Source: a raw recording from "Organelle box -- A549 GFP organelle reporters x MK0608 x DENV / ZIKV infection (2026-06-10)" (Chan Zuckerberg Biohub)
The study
Live A549 human lung adenocarcinoma cells carry one GFP organelle marker and one mCherry virus reporter. Wells receive MK-0608, an inhibitor of viral genome replication, or DMSO vehicle, with or without virus, and are imaged in 3D on a spinning-disk confocal.

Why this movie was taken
It is one field of well 01, uninfected with 30 µM MK-0608, a drug-only comparison for the uninfected DMSO wells and the Zika-infected wells with either treatment. Top left: GFP-G3BP1, a stress granule marker (maximum projection, perhaps not the cells' whole depth). Top right: label-free phase, one plane. Bottom left: mCherry pAL17, a ZIKV translocation sensor; from general knowledge, not the record, such sensors are anchored in the endoplasmic reticulum and move into the nucleus when cut by viral protease. Bottom right: merge, GFP green, mCherry magenta. Four frames, at 0, 6, 12 and 18 h after the first; 0.352 µm per pixel. Contrast is fixed, gamma 0.7, and bright parts can saturate; bleaching, drift and focus are uncorrected. Cells can move, divide or detach unseen between frames. Fields of one well may overlap and are not independent replicates.

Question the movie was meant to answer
In uninfected cells given MK-0608, how are G3BP1 and the Zika sensor distributed, and does either, or the cell layer, change over 18 h?

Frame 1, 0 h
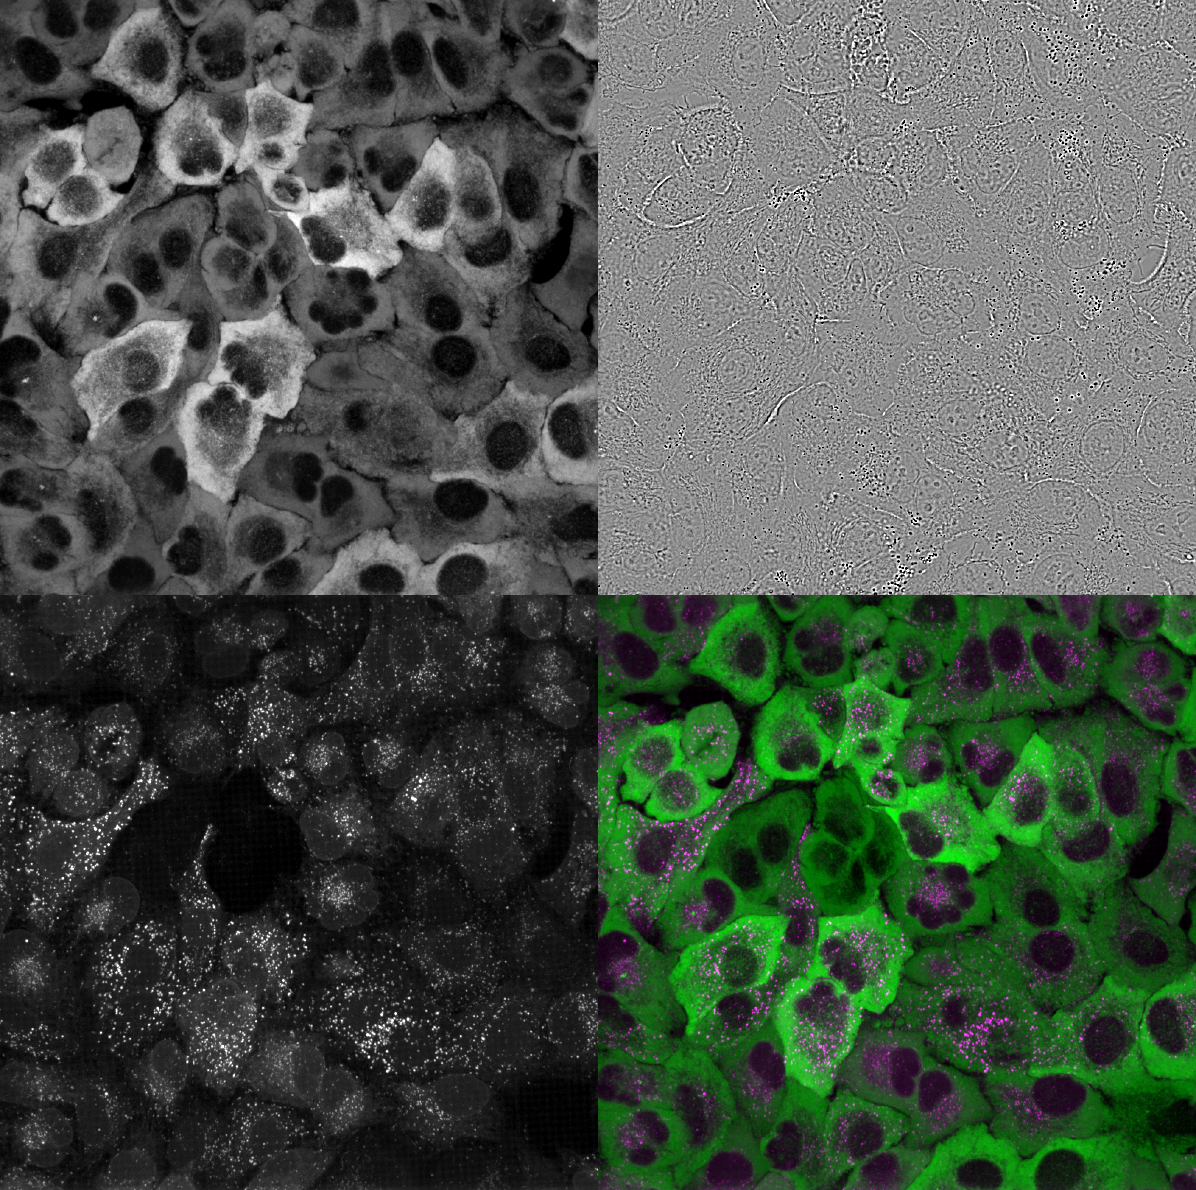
These A549 cells form a nearly confluent epithelial layer, and each reporter tests a different response. G3BP1 is an RNA-binding protein that normally stays dispersed in the cytoplasm. When stress stalls translation, it condenses with untranslated mRNA into stress granules. The Zika sensor should stay tethered to the ER unless viral protease cuts it and frees its mCherry to enter nuclei. With no virus there is no protease and no viral polymerase for MK-0608 to block, so this well asks whether the drug alone stresses cells or disturbs either reporter.

At this first time point G3BP1 is mostly diffuse and excluded from nuclei. A few cells hold isolated specks, but none shows a field of large granules, so there is little sign of a widespread stress response. Brightness differs severalfold between neighbours, probably reflecting reporter expression. The sensor appears mainly as cytoplasmic puncta, often clustered beside nuclei; these may be aggregates or lysosomal mCherry. Many nuclei show as faint discs with a thin bright rim: the rim fits sensor in the nuclear envelope, which is continuous with the ER, while the fill is a virus-independent baseline or out-of-focus light. A central group of cells has almost no sensor. A thin sensor-positive cell splits it into a dim binucleate-looking cell and a compact group of four with essentially none, so these may be two lineages. Many nuclei are lobed or multiple, suggesting earlier faulty divisions, whose cause one frame cannot assign. One rounded cell has G3BP1 throughout except for a narrow dark bar across its middle, probably the chromosomes of a metaphase plate.

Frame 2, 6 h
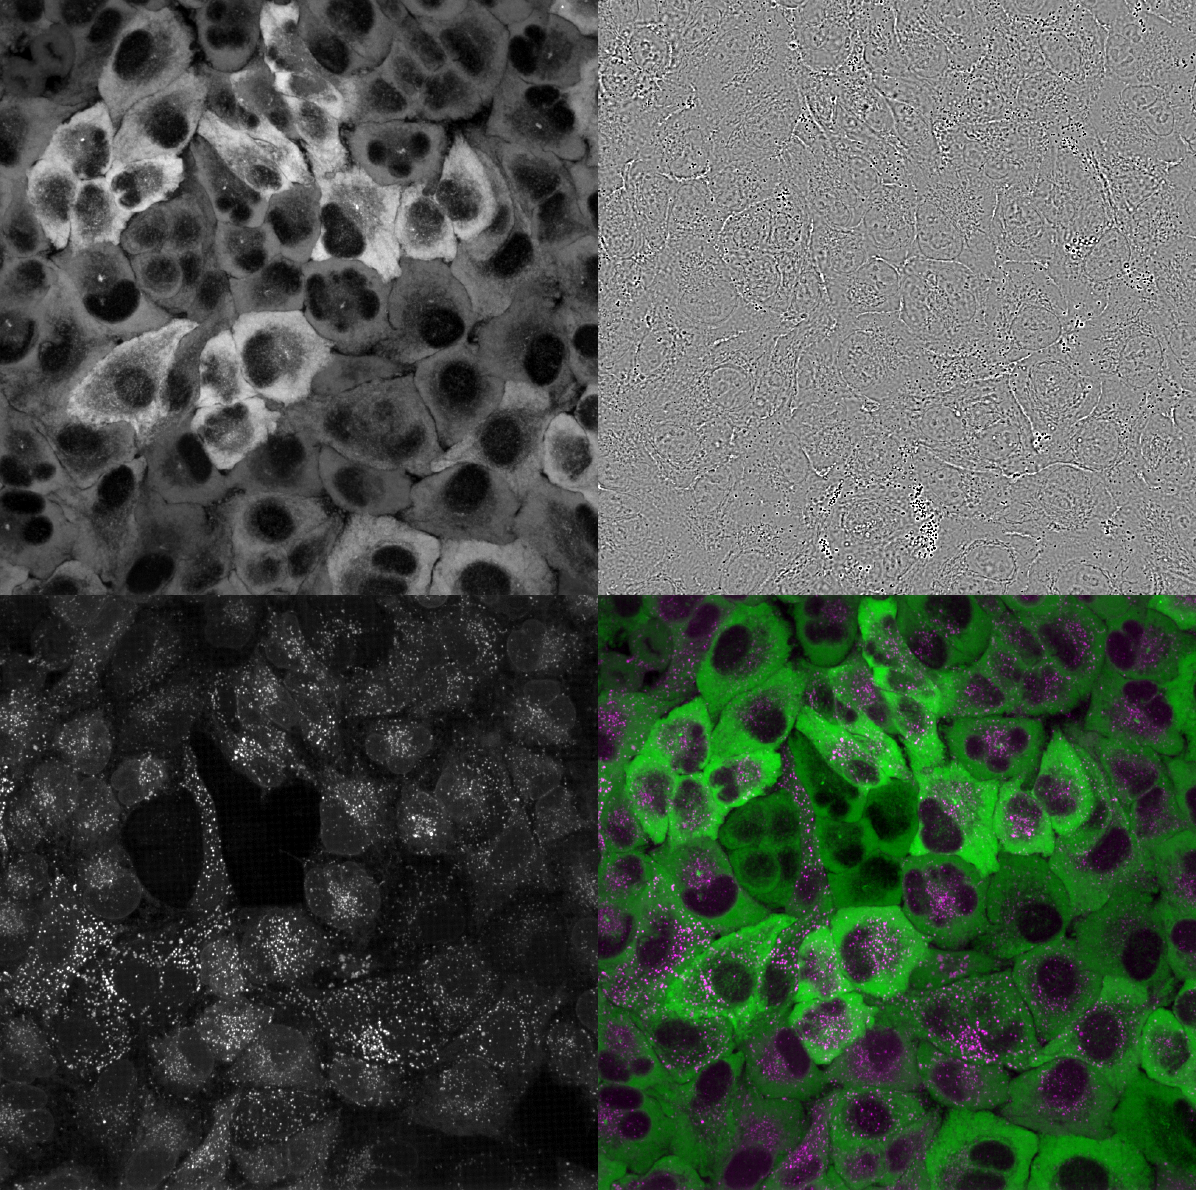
The layer keeps proliferating and rearranging under MK-0608 without mounting a visible stress granule response. The metaphase-like cell is gone, and where two strong G3BP1 expressers bordered it there are now four flat ones; it and its neighbours probably divided or moved, though daughters cannot be assigned. Near the layer's upper corner another cell has rounded up with an irregular dark bar at its centre, so a second cell is probably in mitosis. Lower down, three bright G3BP1 cells replace two, which also suggests a division.

The thin sensor-positive cell has pushed its leading tip about 30 µm farther between the sensor-poor cells and now separates them completely. On one side the compact group has spread into flat cells that still have no detectable sensor; on the other, four close-packed nuclei replace the binucleate-looking cell and keep its faint, uniform sensor level. That match favours division in place over exchange across the thin cell, although six hours leaves migration possible.

G3BP1 stays diffuse, but more cells now show one or two tiny foci beside the nucleus or between its lobes. That central position hints at material gathered near the centrosome, though focus could contribute. The sensor remains punctate with no nuclear accumulation, as expected without viral protease. The many-lobed nucleus persists, so that cell tolerates its abnormal nucleus.

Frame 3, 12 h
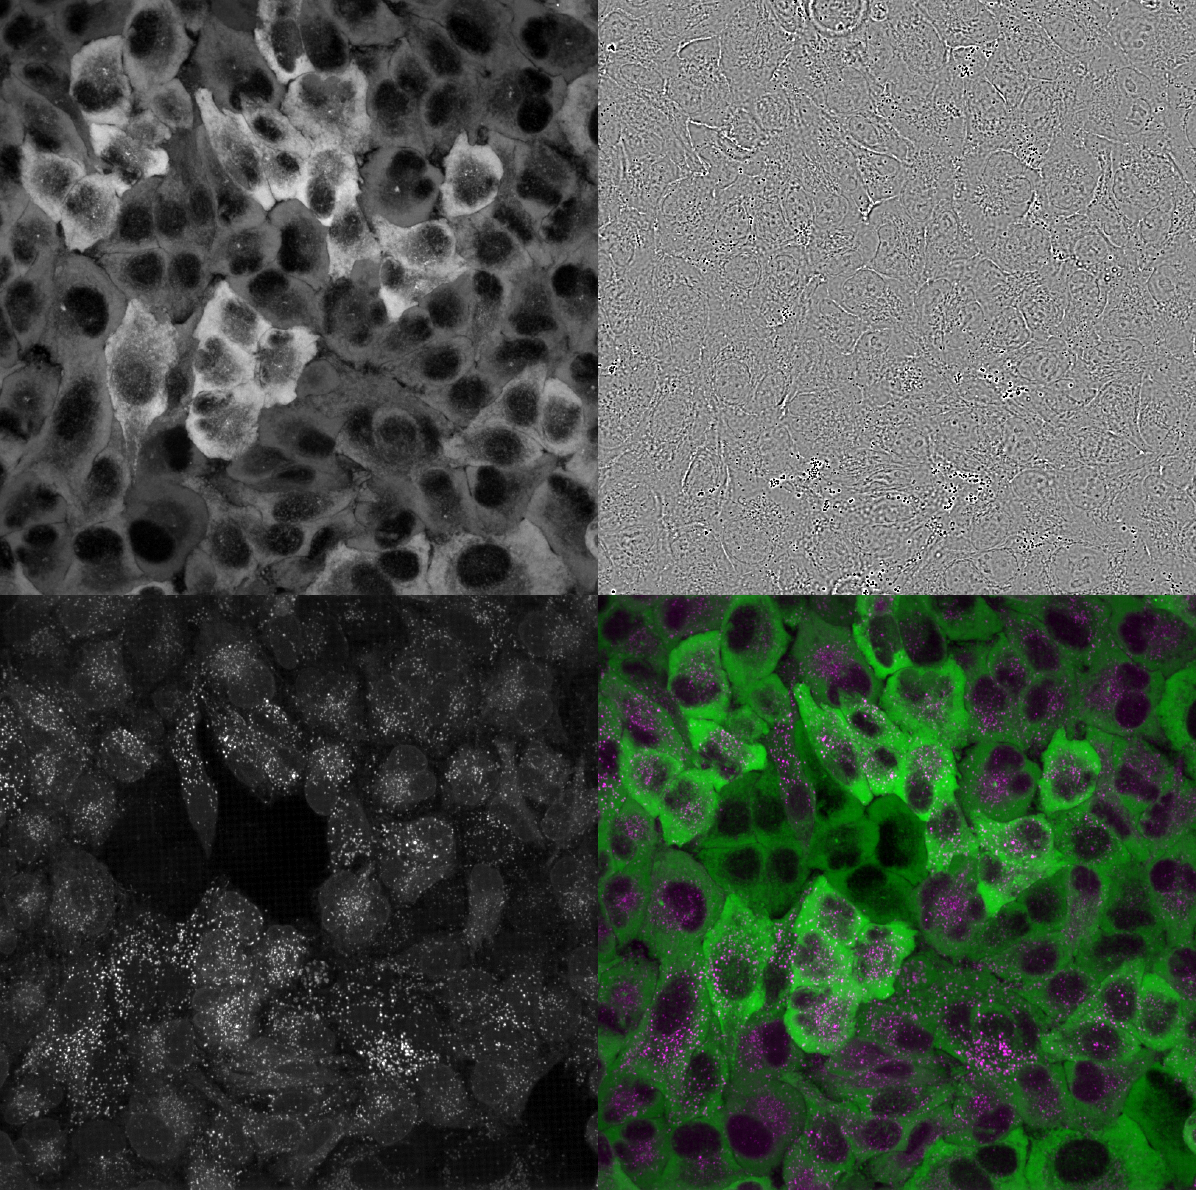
Division and migration still dominate, so MK-0608 alone has not halted the layer by 12 h. The small group of strong G3BP1 expressers has gone from three cells to four. On the opposite side large single-nucleus cells have given way to smaller, closely packed ones: a patch about 75 µm across holds roughly 15 nuclei where there were eight or nine. Such a rise within six hours is more than division alone is likely to give, so neighbours have probably moved in as well. The thin sensor-positive cell is migrating upward: its nucleus has moved about 30 µm and its rear has followed, so the sensor-poor groups it separated now meet below it. They stay distinguishable, one faint and one without detectable sensor. Both have spread into flat cells with distinct nuclei.

In the large cell below that carries a dense sensor cluster, a round profile with its own rim of cytoplasm and a nucleus-like centre now stands out between two nuclei, where only a faint smaller spot was visible at 6 h. It may be an overlying or engulfed cell, which the projection cannot resolve.

G3BP1 remains diffuse, with only isolated foci; the one beside the lobed nucleus in the upper cell persists, unlike a spreading granule response. The sensor stays punctate without clear nuclear accumulation.

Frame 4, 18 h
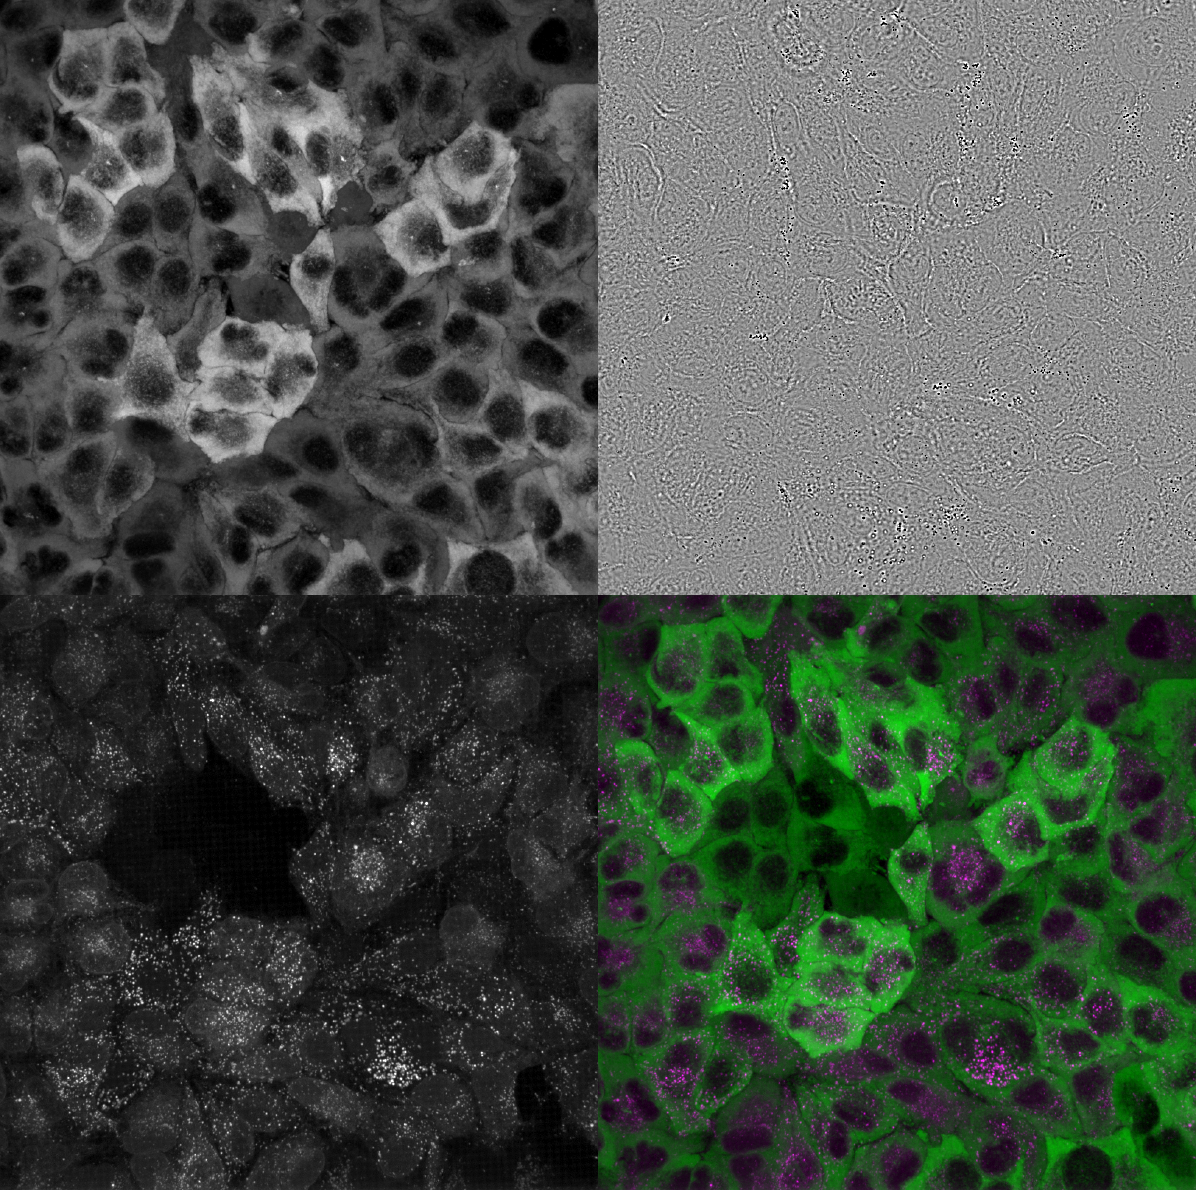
The layer is still rearranging at 18 h, and MK-0608 alone has produced neither a stress granule response nor clear nuclear accumulation of the sensor. The thin sensor-positive cell has migrated almost another 30 µm upward and out from between the sensor-poor groups, which now adjoin along their whole border as one patch, still with a faint side and a side without detectable sensor. Two cells on the sensor-free side, where nucleated cells lay at 12 h, plus a neighbour just outside the patch, now have smooth, dimmer G3BP1 with no dark nucleus. Nuclear envelope breakdown in mitosis could mix G3BP1 this way, but none shows the bar-shaped chromosome gap of the 0 h metaphase-like cell and at least one looks flattened; nuclei outside the projected depth or dying cells remain possible.

The four strong G3BP1 expressers have packed together without increasing in number, and the flank that filled by 12 h has gained no more nuclei. The ringed round profile in the large cell below is gone, leaving bright G3BP1 between its two nuclei; a cell that slid away, left its host or was digested would all fit. Farther up, a bright cell's nucleus is bent into a crescent against a neighbour, suggesting overlap or early engulfment. The ring-nucleus cell is still recognisable by the sensor cluster at its centre, but the upper lobed cell with the persistent focus can no longer be followed confidently.

Foci remain sparse and the sensor punctate. Whether the drug slows division needs the DMSO wells.

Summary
G3BP1 reports whether stalled translation is driving mRNA into stress granules, and the Zika sensor should release mCherry into nuclei only when viral protease cuts it. Without virus, this movie tests the drug and the baseline of both reporters. At 0 h, G3BP1 was mostly diffuse in the cytoplasm, the sensor was punctate with faint rimmed nuclear discs, and one cell was probably in metaphase. By 6 h that cell was gone, another had probably entered mitosis, and strong G3BP1 expressers had gone from two to four beside the first and from two to three lower down. By 12 h the lower group was four, and on the opposite flank nuclei had risen from eight or nine to about 15 in one patch, too fast for division alone to be likely, so cells probably moved in. At 18 h neither had increased further, and a few cells had smooth G3BP1 with no visible nucleus. Meanwhile the thin sensor-positive cell pushed between two sensor-poor groups by 6 h, then migrated up and out at about 30 µm per 6 h, leaving one continuous patch. G3BP1 foci remained sparse.

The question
Largely answered for the reporters. All four frames show G3BP1 mostly diffuse, so 30 µM MK-0608 caused no visible widespread stress granule response at these times; a transient one between frames could be missed. Compact foci numbered 14 to 26 per frame, against 17 to 35 in two uninfected DMSO fields, whereas in a Zika-infected DMSO field the same count rose from 36 to 412, so granules would have been detected. Nuclear mCherry stayed level here but roughly doubled in that infected field; faint baseline leakage cannot be excluded. The brightest puncta dimmed by about 30% over 18 h, and by about 25% in the DMSO fields, so bleaching or another change common to all wells is likelier than a drug effect. The cell layer did change: probable mitoses, more and smaller nuclei in places, migration and crowding. Lobed nuclei and sensor-poor cells also occur in DMSO. Whether the drug alters the division rate is still open, because nuclei were not counted reliably across fields and a few fields per well are not replicates.

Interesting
1. Sensor-poor cells kept G3BP1 through 18 h and formed two groups, one with a faint, uniform sensor signal and one with none detectable, each keeping its level. They may be two clones that lost, silenced or poorly received the sensor. I am fairly confident of the two levels, less of the ancestry. Frequent imaging with lineage tracking, then sorting and measuring sensor DNA and RNA, would test this; such cells would be blind to infection.

2. Sensor puncta dominate over any ER network, and one large cell low in the layer keeps a dense cluster in all frames. Fluorescent mCherry persists in lysosomes (PMC3931630), so it may be collecting there, or aggregating. I am confident of the puncta, not their identity; LAMP1 and ER co-labelling and lysosomal inhibition would separate these.

3. A ringed, nucleus-like profile appeared in that large cell by 12 h and was gone at 18 h, and crescent nuclei lay against neighbours at 0 and 18 h. Crescent host nuclei mark entosis, and engulfed cells can leave alive (PMC7563411), but overlap in a projection looks similar, so confidence is low. Full-depth imaging every few minutes with membrane and DNA markers, in DMSO and drug wells, would decide.

